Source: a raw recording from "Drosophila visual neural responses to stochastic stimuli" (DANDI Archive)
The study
The authors image neurons of the motion-detection circuit in the optic lobe of living fruit flies viewing visual stimuli. They alter ion channel expression in single cell types to ask how the timing of excitatory and inhibitory inputs relates to the speed tuning of motion detection.

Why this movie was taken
It is one of many recordings in the collection, here from a female control fly with no manipulation listed (Mi1_GC6f); other files include Mi1 knockdown flies. Mi1 neurons, medulla inputs that excite T4 motion detectors, carry GCaMP6f (brighter when calcium rises). Single panel, greyscale two-photon fluorescence, 930 nm excitation. The clip is an excerpt (raw frames 8327-9106 of 11576), four raw frames averaged per movie frame, about 0.31 s apart, 0 to 59.69 s, assuming 13 Hz (the series header says 3 Hz, taken to be an error). Averaging hides fast changes. Smoothed by 1 px; fixed contrast; apparently already motion-corrected, so black margins and jumps may occur; bleaching not corrected. Scale and orientation unknown; no structures labelled. The stimulus shown during this clip is not stored; horizontal stripes or uniform flicker are probably stray stimulus light. The clip was not chosen for its content and may be uneventful.

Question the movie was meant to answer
How does calcium in unmanipulated Mi1 neurons vary over time, and where, during a session with visual stimuli?

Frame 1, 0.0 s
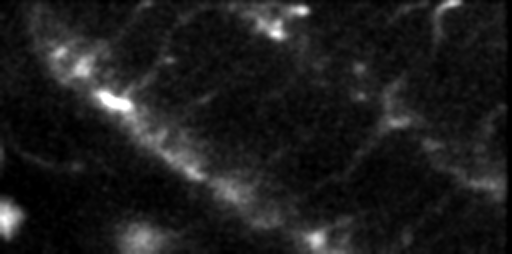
Mi1 neurons carry brightness-increment (ON) signals through the fly's medulla, with one cell per visual column. In other work, each Mi1 sends a neurite from its soma in the medulla cortex down the column, arborizing around layers M1, M5 and M9-M10. The photoreceptor target L1 hyperpolarizes to light and releases less glutamate, relieving inhibition through GluClα chloride channels. Mi1 therefore depolarizes at light onset, calcium enters, and its terminals release acetylcholine onto T4 dendrites in M10, where its timing relative to other inputs helps set speed tuning. This control recording asks how that calcium normally varies across Mi1 arbors during visual stimulation.

Here the arbors of many Mi1 cells line up in a continuous oblique band, as expected of one medulla layer, while thin neurites leave it toward sparser arbors deeper in the tissue or at another level. The rounded bodies on the band's opposite side are probably somata, which would make the band a distal layer, though that is not labelled. GCaMP6f signal is very uneven: one short stretch, perhaps one or two columns, far outshines its neighbours. A single frame cannot say whether that stretch holds high calcium or simply more indicator or more membrane in focus; its changes over time will help decide.

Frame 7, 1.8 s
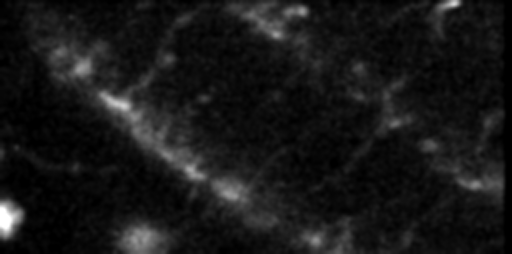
Calcium is falling together in several Mi1 columns, not only in the arbor that outshone its neighbours. Over 1.8 s that arbor's GCaMP6f signal drops by nearly half, the arbors beside it at the band's near end by about 40%, and a cluster of arbors in the deeper row by about 30%; the mid-band loses about a fifth. The start-bright arbor still stands well above the mid-band. This settles much of the earlier question: extra indicator or membrane alone would not fade this way, so much of the opening brightness was probably a calcium load shared by these neighbouring columns, strongest at the near end.

The decline outlasts the few hundred milliseconds GCaMP6f usually needs to release calcium, so depolarization is probably waning gradually, with pumps and exchangers removing calcium as entry slows. L1 glutamate returning after an ON response could do this, but the stimulus is unknown. A spot near the band's far end dims sooner, mostly by 0.6 s, so not every column follows this time course.

The probable soma at the edge brightens by about a fifth and a neurite beside the fading arbor becomes clearer, so a small focal shift may contribute.

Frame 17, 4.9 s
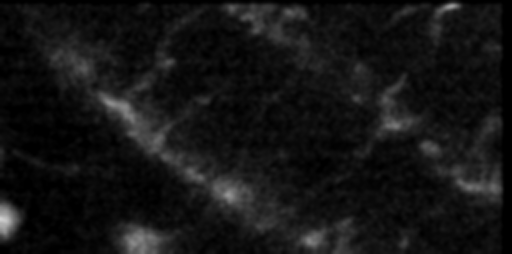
Calcium in the Mi1 arbors settles to a lower, more even level, with no new column-wide transient. The stretch that was bright at the start, the near-end arbors, the deeper cluster and the mid-band all lose roughly another third, and the near-end arbors lose their distinct puncta. The start-bright stretch keeps a lead over the mid-band. This shared settling fits depolarization having waned, leaving resting calcium plus differences in indicator and membrane, though a stimulus-free period cannot be confirmed.

The probable soma at the edge also fades, by about 40%, mostly between 2.5 s and 4.0 s, and then roughly levels off; the other probable soma dims by about 15%. Somatic calcium could be falling after the arbors, since cell bodies clear calcium slowly. Tissue movement is also likely: a thin neurite leaving the band is sharper at 4.9 s while others fade, and a branched arbor in the deeper row dims by 3.4 s and then returns. Such mixed changes suggest processes moving through the focal plane on top of the calcium decline.

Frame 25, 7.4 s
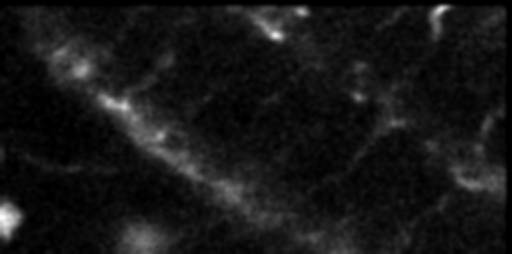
Calcium begins to climb again in the near-end Mi1 columns. From about 5.5 s the arbors at the band's near end nearly double in GCaMP6f signal, and a compact spot within them stands out; over the same two seconds the start-bright arbor, the deeper cluster and the mid-band gain about 35-50%, with a brief dip in the start-bright arbor at 7.1 s. The neurite attached to that arbor does not brighten, so calcium entry into many arbors, probably through shared L1 disinhibition, explains this better than refocusing, though the stimulus is unknown.

The rise does not reach the whole tissue. The far-end spot and the branched arbor of the deeper row fade instead, and the thin neurite leaving the band disappears after 4.9 s, which probably reflects tissue moving through the focal plane. In the deeper cluster a compact core resolves as it brightens, so focus may add to its rise.

The two probable somata diverge: the one at the edge brightens by about a third, with the near-end columns, while the other rises briefly and then dims.

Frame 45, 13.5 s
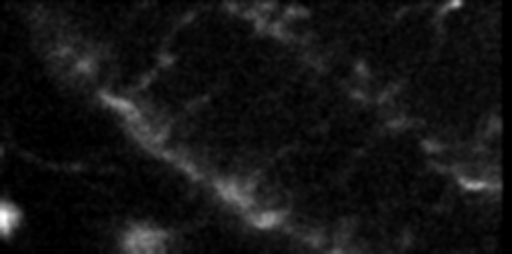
Calcium rises further in the near-end Mi1 columns, stays high for about four seconds, then falls. In the start-bright arbor GCaMP6f signal jumps by 8.3 s and then fluctuates, with peaks near 8.3, 9.2, 10.2 and 11.4 s and partial dips between them, before dropping to its quiet level by 12.6 s. The neurite beside it stays visible as the arbor dims, so losing focus alone is a weak explanation.

The near-end arbors, the deeper cluster and, more weakly, the mid-band share this bout and its end; at 10.2 s nearly the whole band is brighter. Shared depolarization of neighbouring columns, probably by L1 disinhibition, would fit, but the stimulus is unknown.

Another deeper-row arbor, farther along, brightens to about 1.7 times its level between 7.4 and 9.8 s and stays raised to 12.9 s, and its process heading deeper thickens from 11.1 s. That timing lags the near-end bout, so another column may be admitting calcium, although its core also sharpens.

At the band's sparser end a distinct spot doubles within about 0.6 s, by 13.5 s. That could be local calcium entry, but the tissue is also shifting, as neurites and varicosities change shape.

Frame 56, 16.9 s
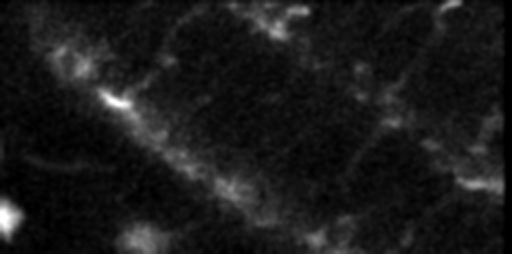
Calcium climbs a third time in the Mi1 arbor that was bright at the start. It stays low until 15.7 s, then GCaMP6f signal rises steeply through 16.3 s and is still rising at 16.9 s. The attached neurite and the band just beyond it barely change, so local calcium entry explains this better than refocusing. Arbors at the band's near end and the deeper cluster brighten as well, strengthening the case that neighbouring columns share a drive, probably L1 disinhibition.

Farther along, a deeper varicosity and a spot near the band's sparser end brighten together at 15.7 s and peak near 16.3 s; the varicosity then fades sharply. A thin neurite from the varicosity points roughly toward that spot, so they may be two layers of one Mi1 cell depolarizing together. The neurite also sharpens, however, so focal movement may contribute. The distinct spot noted at 13.5 s has meanwhile faded, leaving the columns out of step.

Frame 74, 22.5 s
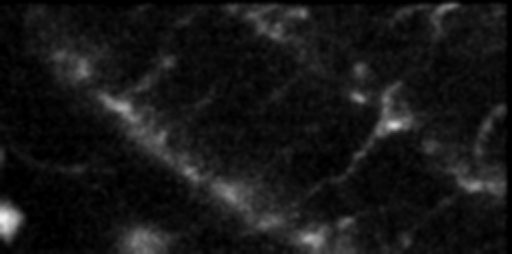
Calcium rises across much of the Mi1 band, peaking at 19.7 s. The arbor that was bright at the start falls by 17.8 s, climbs again from 18.2 s and peaks at 19.7 s. Mid-band arbors join at 19.4-19.7 s, some nearly doubling over their quiet level, a stronger mid-band response than in the bout at 8-12 s. The near-end arbors, the deeper cluster and the spot near the sparser end are bright then too. The probable somata change little, so calcium entry into many arbors, probably through shared L1 disinhibition, explains this better than a general brightness change. The start-bright and mid-band arbors are back down by 20.6 s, whereas the sparse-end spot stays bright, so its rise is partly separate. The start-bright arbor rebounds at 21.5 s, then falls with the near-end arbors, ending the bout by about 22 s.

The deeper varicosity and its neurite strengthen mostly after 19.7 s, probably largely as they enter focus. That neurite now runs almost to the band, but toward the stretch beside the sparse-end spot, and the two differ in timing here, which weakens my suggestion that they belong to one cell.

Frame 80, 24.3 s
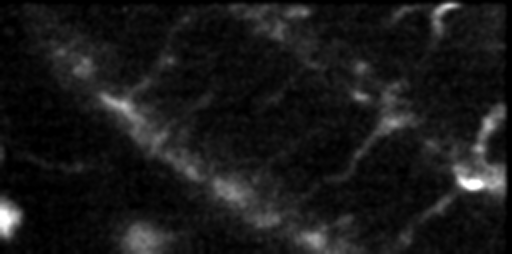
Calcium surges in one Mi1 cell of the deeper row, in a column whose arbor had been only moderately bright. The GCaMP6f signal begins to climb at 23.4 s, rises steeply by 23.7 s and stays high to 24.3 s. The thicker process continuing deeper brightens with it, as does the neurite toward the band by 24.0 s, so depolarization probably spreads through much of this cell. Both the arbor and its neurites were already visible before the surge, making refocusing alone a weak explanation.

A process on each side of this arbor fits the known Mi1 plan, with the band probably M1 and this row probably M5, the deeper process heading for M9-M10.

The neighbouring varicosity fades after 23.4 s as its neurite loses its link to the band, probably partly through focal drift. The band shows no comparable rise, so this drive looks column-specific, perhaps local L1 disinhibition, unlike the near band-wide rise at 19.7 s.

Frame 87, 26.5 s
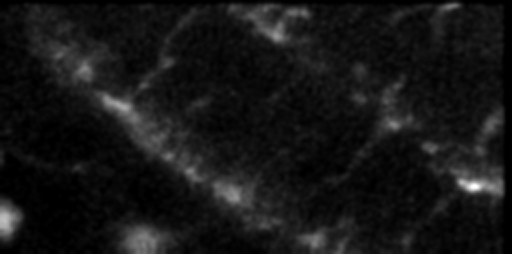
Calcium is falling in the deeper-row Mi1 cell that surged at 23.4-24.3 s, but unevenly. Its process heading deeper holds through 24.6 s and is much dimmer by 26.2 s. The arbor's fringe thins while its core shrinks slowly and stays the brightest spot in the deeper row at 26.5 s. The neurite toward the band also weakens, apart from a sharper moment at 24.9 s. A decline over about two seconds is slower than the indicator's usual decay, so depolarization is probably waning gradually. The core may keep admitting calcium at its synapses, or simply hold more indicator, and display saturation hides its early decline.

Focal drift probably contributes: a hooked process elsewhere in the deep tissue shortens, while the neurite beside the start-bright arbor becomes clearer and a small varicosity emerges between the two deeper-row arbors.

The start-bright arbor has only a small bump at 24.6 s, well below its earlier peaks, and is then quiet until a slight rise at 26.5 s. The near-end columns therefore stay near rest while this cell is loaded, consistent with separate drives. The probable soma at the edge dims by over a third between 24.6 and 26.5 s, from falling calcium or movement.

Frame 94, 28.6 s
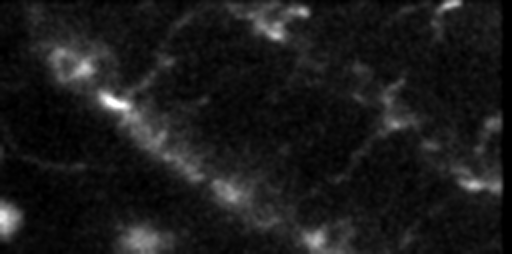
Calcium climbs again in the start-bright Mi1 arbor while the deeper-row cell that surged at 23.4 s rallies briefly and then loses most of its remaining load. The start-bright arbor's GCaMP6f signal steps up at 27.1 s, roughly holds, jumps at 28.0 s, dips at 28.3 s and is high again at 28.6 s. Its attached neurite brightens little, so refocusing alone is a weak explanation. The near-end arbors rise from 27.1 s, and the deeper cluster is stronger at 28.0 and 28.6 s, again favouring a drive shared by neighbouring columns, probably L1 disinhibition. They also share the 28.3 s dip, but the mid-band texture blurs then, so focal movement may cause part of it.

The near-end arbors form a clear ring around a dark centre, a shape that shows when they are bright, perhaps Mi1 dendrites encircling unlabelled axons of their column.

The deeper-row cell's signal regains about a fifth by 27.4 s, then falls by 28.0 s and on to 28.6 s. Its neurite toward the band is clearer at 27.1-27.7 s, so the rally could be renewed calcium entry or drift.

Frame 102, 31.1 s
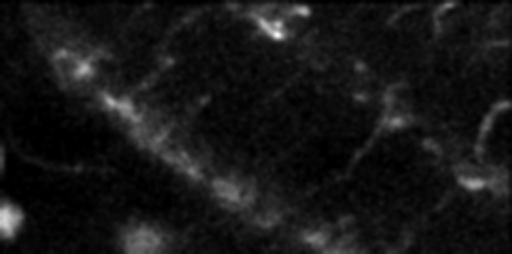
Calcium drops in the start-bright Mi1 arbor, recovers, then drops again. Its GCaMP6f signal is high through 28.9 s, much lower at 29.5 s, climbs through 30.2 s to a second peak at 30.8 s, and falls by 31.1 s. The attached neurite stays visible throughout, favouring real calcium changes, probably as L1 glutamate input waxes and wanes, although the stimulus is unknown.

The near-end arbors dim, return to their earlier level at 30.8 s, and fall again in step. The mid-band and the deeper cluster also peak at 30.8 s, so the second rise is shared. The cluster had already faded by 28.9 s and stays brighter at 31.1 s, so it follows the near-end columns less closely in this stretch.

The deeper-row cell that surged at 23.4 s stays low, its core regaining definition at 31.1 s as its neurite toward the band sharpens. The hooked process nearby lengthens from 30.2 s and thin processes appear beside it, so refocusing probably explains that recovery and may exaggerate the arbor's last fall.

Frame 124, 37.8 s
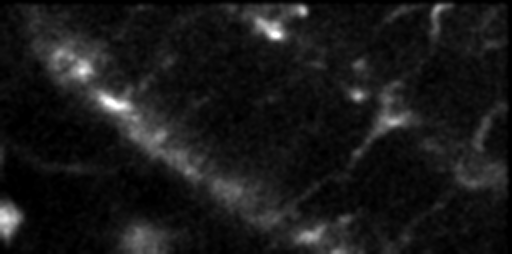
Calcium stays low in the start-bright Mi1 arbor for about five seconds, then surges. Its GCaMP6f signal is weak from 31.4 to 36.3 s, nearly doubles within about 0.3 s by 36.6 s and is high at 37.8 s. The near-end arbors and deeper cluster follow the same sequence. The attached neurite, clear during the quiet period, does not brighten and is fainter by 37.8 s, so shared depolarization of neighbouring columns, probably by L1 disinhibition, fits best. Onsets of these bouts have now come near 7, 17, 27 and 36.6 s, with quiet spells of similar length between them, as a repeating stimulus would produce, although the stimulus is unknown.

Mid-band arbors rise too, by about a third, far less than the near-end columns. The probable soma at the edge brightens by a similar fraction over the second after the onset; the other does not.

Focal movement still contributes. The varicosity's neurite again reaches the band by 37.8 s, and a small deeper spot beside it brightens. The cell that surged at 23.4 s loses its compact core to a dim ring, while its deeper process disappears and returns. Those changes cannot be read as calcium alone.

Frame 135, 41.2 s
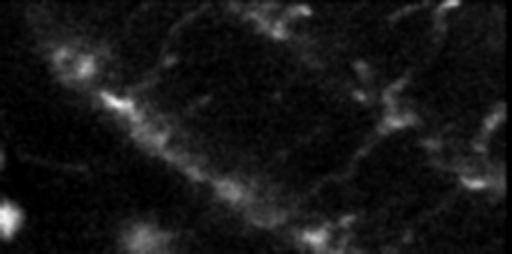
Calcium in the start-bright Mi1 arbor peaks at 38.5 s, falls by 39.4 s to a middling level and rises once more at 40.9 s, without returning to the quiet level seen before this surge. The near-end arbors and deeper cluster are dimmer by 39.1-39.7 s and partly recover by 40.0-40.6 s, when the mid-band is also brighter, so depolarization has probably weakened without ending, perhaps as L1 glutamate input partly returns. The probable soma at the edge is brightest at 40.0 s, while the other changes little; that edge cell may belong to one of the active columns.

The start-bright arbor's neurite can be followed past a small varicosity, curving toward the deeper cluster, as in some earlier frames. It stays thin and faint. If it reaches that cluster, the two could be M1 and M5 arbors of one Mi1 cell. Their matching rises do not show this, because the near-end arbors match both just as well; a drive shared by several columns would do the same.

The cell that surged at 23.4 s regains a compact bright edge from 38.5 s, strongest at 41.2 s, as its deeper process changes shape. Refocusing is likelier than a new surge. The neighbouring varicosity dims as its neurite again loses the band.

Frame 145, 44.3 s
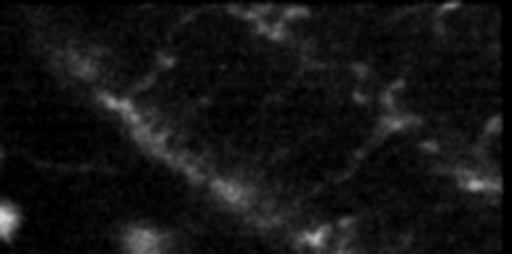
Calcium ebbs further in the start-bright Mi1 arbor: its GCaMP6f signal falls mostly by 42.2 s, wavers, and is low again at 44.3 s. The near-end arbors fall with it, losing most of their signal over the same second and reaching their quiet level by about 43.1-43.4 s, and their ring dissolves into haze. The deeper cluster also dims early and shows no new surge, while mid-band arbors hold roughly steady until 44.0 s. Depolarization has probably waned in these near-end columns, with pumps clearing the remaining calcium, though the unknown stimulus leaves the cause open. The probable soma at the edge declines more slowly, by about a quarter, as expected if cell bodies clear calcium slowly, though movement could do the same.

The start-bright arbor's neurite and its small varicosity are clearer while the arbor is dim, probably because less glow surrounds them or through refocusing. By 43.7 s the neurite arcs almost to the deeper cluster, but a join remains unresolved.

The cell that surged at 23.4 s loses some of its compact edge after 42.8 s as its deeper process weakens; drift or falling calcium could explain this.

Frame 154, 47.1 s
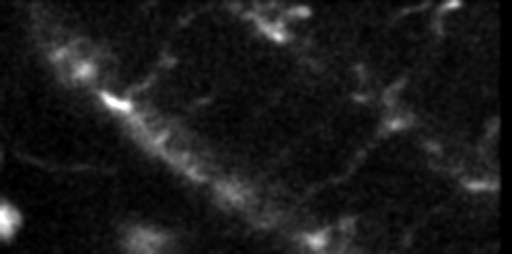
Calcium surges again in the start-bright Mi1 arbor after a quiet spell. Its GCaMP6f signal stays low through 46.2 s, apart from a small bump at 45.5 s, recovers slightly by 46.5-46.8 s and then nearly doubles within about 0.3 s to 47.1 s. The near-end arbors and deeper cluster begin rising by 46.8 s and climb with it, and the near-end ring returns. Mid-band arbors gain about a third. Fast depolarization across neighbouring columns fits best, probably through L1 disinhibition. This onset comes about 10 s after the last, keeping the rhythm of the earlier bouts, so a repeating stimulus is likelier than random activity, though what was shown is unknown.

The probable soma at the edge brightens by about 60% between 45.8 and 47.1 s, with the arbors, while the other holds nearly steady. The edge cell may therefore belong to an active column.

During the quiet spell the start-bright arbor's neurite can be traced almost to the deeper cluster, but it does not share the surge at 47.1 s. It may lie partly out of focus, admit little calcium, or belong to another cell.

The cell that surged at 23.4 s does not join in, consistent with separate drives.

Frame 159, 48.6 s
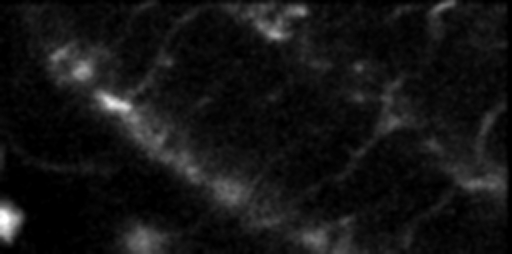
Calcium stays high in the start-bright Mi1 arbor for more than a second after its leap, peaking near 47.7 and 48.3 s and easing by about a quarter by 48.6 s, so depolarization is probably being sustained, perhaps by continued L1 disinhibition. The near-end arbors keep their ring. The deeper cluster holds to 47.7 s, then drops by about a third within 0.3 s and stays lower while the start-bright arbor remains bright. Much of the mid-band and the sparse-end spot fade at nearly the same time, by 48.0-48.3 s, so the columns are parting: the drive may have weakened everywhere but in the near-end columns, or these arbors have left focus together. The probable soma at the edge keeps brightening to 48.3 s, after the arbors' leap.

The start-bright arbor's neurite can be followed as a thin arc past its varicosity to the edge of the deeper cluster. That leaves one Mi1 cell spanning both layers possible, but the cluster fades with the mid-band here rather than with the start-bright arbor, and the join is not resolved.

Focal movement is evident elsewhere. The cell that surged at 23.4 s loses its compact edge as its deeper process lengthens and its neurite toward the band reappears, which argues against a calcium surge.

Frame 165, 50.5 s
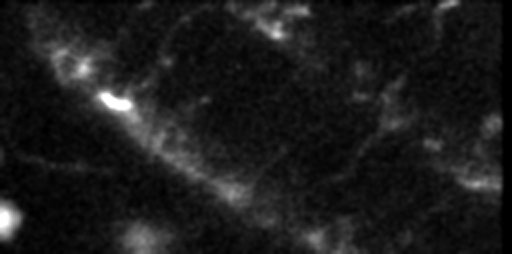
Calcium climbs to a second, higher level in the start-bright Mi1 arbor without first returning to rest. Its GCaMP6f signal dips slightly at 48.9 s, jumps by 49.2 s, eases around 49.8 s and is strongest at 50.2-50.5 s, where display saturation hides the true peak. The near-end ring and the mid-band gain too, each by more than a third, and the deeper cluster by about a quarter, without a jump at 49.2 s. Renewed calcium entry on top of sustained depolarization, shared along the near half of the band, is the likeliest cause, perhaps a further fall in L1 glutamate release, though the stimulus is unknown.

The probable soma near mid-band brightens by about 40% over these two seconds, while the one at the edge varies little. Its signal could be somatic calcium following the mid-band arbors, or the cell body coming into focus. The start-bright arbor's neurite does not brighten and fades by 50.5 s, and the deeper-row varicosity stays dim, so a general brightness change is unlikely.

The cell that surged at 23.4 s loses its neurite toward the band, and its deeper process shrinks to a compact spot, probably through focal drift.

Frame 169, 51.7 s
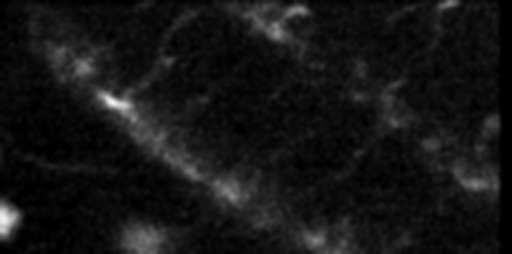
Calcium is falling from its peak in the start-bright Mi1 arbor, but unevenly. Its GCaMP6f signal shrinks out of saturation by 51.1 s, partly recovers at 51.4 s and drops further by 51.7 s, though it is still well above the rest of the band. Depolarization is probably weakening while pumps and exchangers clear calcium, perhaps because L1 glutamate release is rising again, though the stimulus is unknown. The near-end ring drops at once by 50.8 s and again by 51.7 s, the mid-band loses about a third, nearly returning to its quiet level, and the deeper cluster softens by a fifth, so the decline is shared. The probable soma at the edge follows, dimming by about a quarter.

The attached neurite already meets the arbor clearly at 50.8 s, while the arbor is still very bright, and stays traceable as it dims. So the neurite's clarity probably follows focus rather than calcium, and a focal shift may exaggerate the arbor's fall.

The cell that surged at 23.4 s shows no new surge; its neurite toward the band reappears at 50.8-51.1 s and its deeper process briefly lengthens at 51.4 s, again fitting drift.

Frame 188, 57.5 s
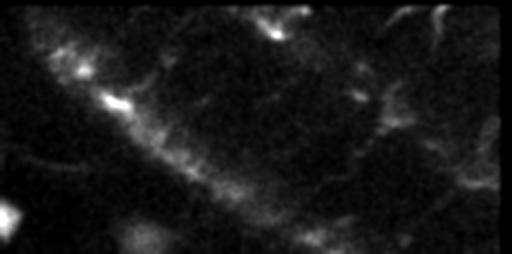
Calcium rests low in the start-bright Mi1 arbor for about three to four seconds, then surges again. Its GCaMP6f signal has dropped by 52.6 s, stays modest through 56.3 s, edges up at 56.6 s and is very bright at 57.5 s. The near-end arbors sink to haze by 53.5 s, begin recovering by 55.7-56.6 s, and now show a bright spot and part of their ring. Mid-band arbors join clearly this time, rising by more than a third after 56.0 s to match their strongest levels in the clip so far. Renewed depolarization of many columns fits best, probably through L1 disinhibition, and it again comes about 10 s after the last onset, though the stimulus is unknown.

The probable soma at the edge nearly doubles between 53.8 s and 57.5 s, beginning before the arbors' surge, so focus as well as calcium may be involved; the other changes little overall.

The deeper cluster also surges by 57.5 s. It had brightened from 54.5 to 55.7 s while the start-bright arbor stayed quiet, however, so local input or refocusing also affects it.

The cell that surged at 23.4 s shows no comparable surge. Its deeper process and neurite sharpen together at 54.8 s, probably through drift.

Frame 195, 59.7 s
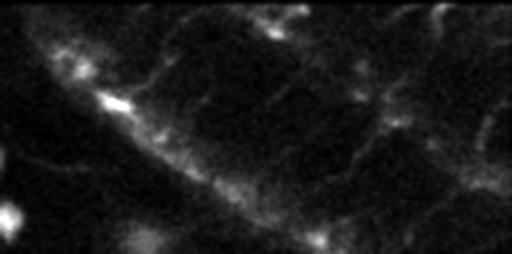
Calcium dips and then recovers in the start-bright Mi1 arbor rather than falling back to rest. Its GCaMP6f signal is lowest at 58.2 s, stays down to 58.8 s, returns at 59.1 s and is again at or near display saturation by 59.7 s. The near-end arbors and the mid-band dim and recover fully in step, and the near-end ring is clear again, while the probable somata change little apart from a modest late rise. Depolarization of these columns therefore probably slackens briefly and strengthens again, perhaps as L1 glutamate release fluctuates, though the stimulus is unknown.

The deeper cluster brightens slightly to 57.8 s, fades by 58.5 s and recovers only in part by 59.7 s. By then the start-bright arbor's neurite arcs past its varicosity almost to the cluster, but it does not follow the arbor's rises. One Mi1 cell spanning both layers remains possible; a drive shared between separate columns explains their usual agreement equally well.

The cell that surged at 23.4 s shows no new surge: its neurite toward the band sharpens around 58.2-58.5 s and its arbor then thins to a compact spot, probably through drift.

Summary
Mi1 neurons relay brightness-increment signals through the medulla, one cell per column. In other work, light reduces glutamate release from L1, and Mi1 depolarizes and admits calcium, with GABA receptors also shaping the response [PMC6845231]; Mi1 then excites T4. Here Mi1 arbors form a band, probably layer M1, with sparser arbors deeper, probably M5. Calcium alternated between high and low about every 10 s, most strongly in the near-end columns. It fell from its opening level by about 2 s, was high at roughly 7-12, 17-22, 27-31, 36.6-42, 47-52 and from about 56.7 s, and was low between. In each bout the start-bright arbor and near-end arbors roughly doubled, the deeper cluster gained about half and the mid-band about a third, almost in step. One deeper-row cell surged separately at 23.4-24.3 s, during a near-end quiet spell, then declined over several seconds. The probable soma at the edge varied about twofold and partly followed the bouts; the other varied less. The band's far end, the deeper varicosity and many neurites changed on other, slower courses, probably partly through focal drift. L1 disinhibition probably drove the rises, but the stimulus is unknown.

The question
The movie answers this partly. Mi1 calcium varied as a regular alternation, with bouts of about 4-5 s that rise within about a second or two, fluctuate, and fall. It was graded along the band: strong at the near end, weaker in the middle, absent or masked at the far end. The best evidence is the start-bright arbor, high at 0.0 s, low at 32.3 s and high at 47.1 and 59.7 s, while the contrast of the neurite beside it stayed the same, which argues against refocusing. The 19.7 and 57.5 s frames show wider recruitment, and 23.4-24.3 s shows a deeper-row cell acting largely alone. Without stimulus timing these cannot be called visual responses. Display saturation hides peak sizes, averaging hides fast kinetics, and drift makes the deeper arbors less certain. One control fly cannot define normal variation.

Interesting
A cycle of 9.8 s accounts for about 60-77% of the variance in the start-bright and near-end arbors, more than slow random fluctuation produced in simulation. Two of three other control recordings, one from another fly, contain Mi1 arbors with a cycle of about 10 s, not all in the same phase. A repeating stimulus is therefore likelier than a private network rhythm. Mi1 responds to alternating 5 s light and dark flashes with a peak and plateau [PMC6845231], which resembles these bouts but does not identify the stimulus. Confidence is high for the cycle, moderate for the cause; the period assumes 13 Hz. Aligning the full recording to the stimulus log would test it.

The start-bright arbor and deeper cluster often rise together, and a neurite arcs between them, but this does not show one cell: the near-end arbors match the cluster at least as well, and the neurite does not share the rises. In another control fly, a neurite joining two arbors roughly tripled in brightness with them. The neurite here may be out of focus, weakly excited or part of another cell. Confidence in one cell is low. Sparse labelling with volumetric imaging would test it.

The deeper-row surge at 23.4 s raised calcium in the arbor and in the processes on both sides, while the near-end columns were quiet. Its receptive field may have met a different part of the stimulus, or its activity may have been unrelated. It did not recur at that size, so confidence in the surge is moderate and in the cause low. Mapping each column's receptive field in the same plane would test it.

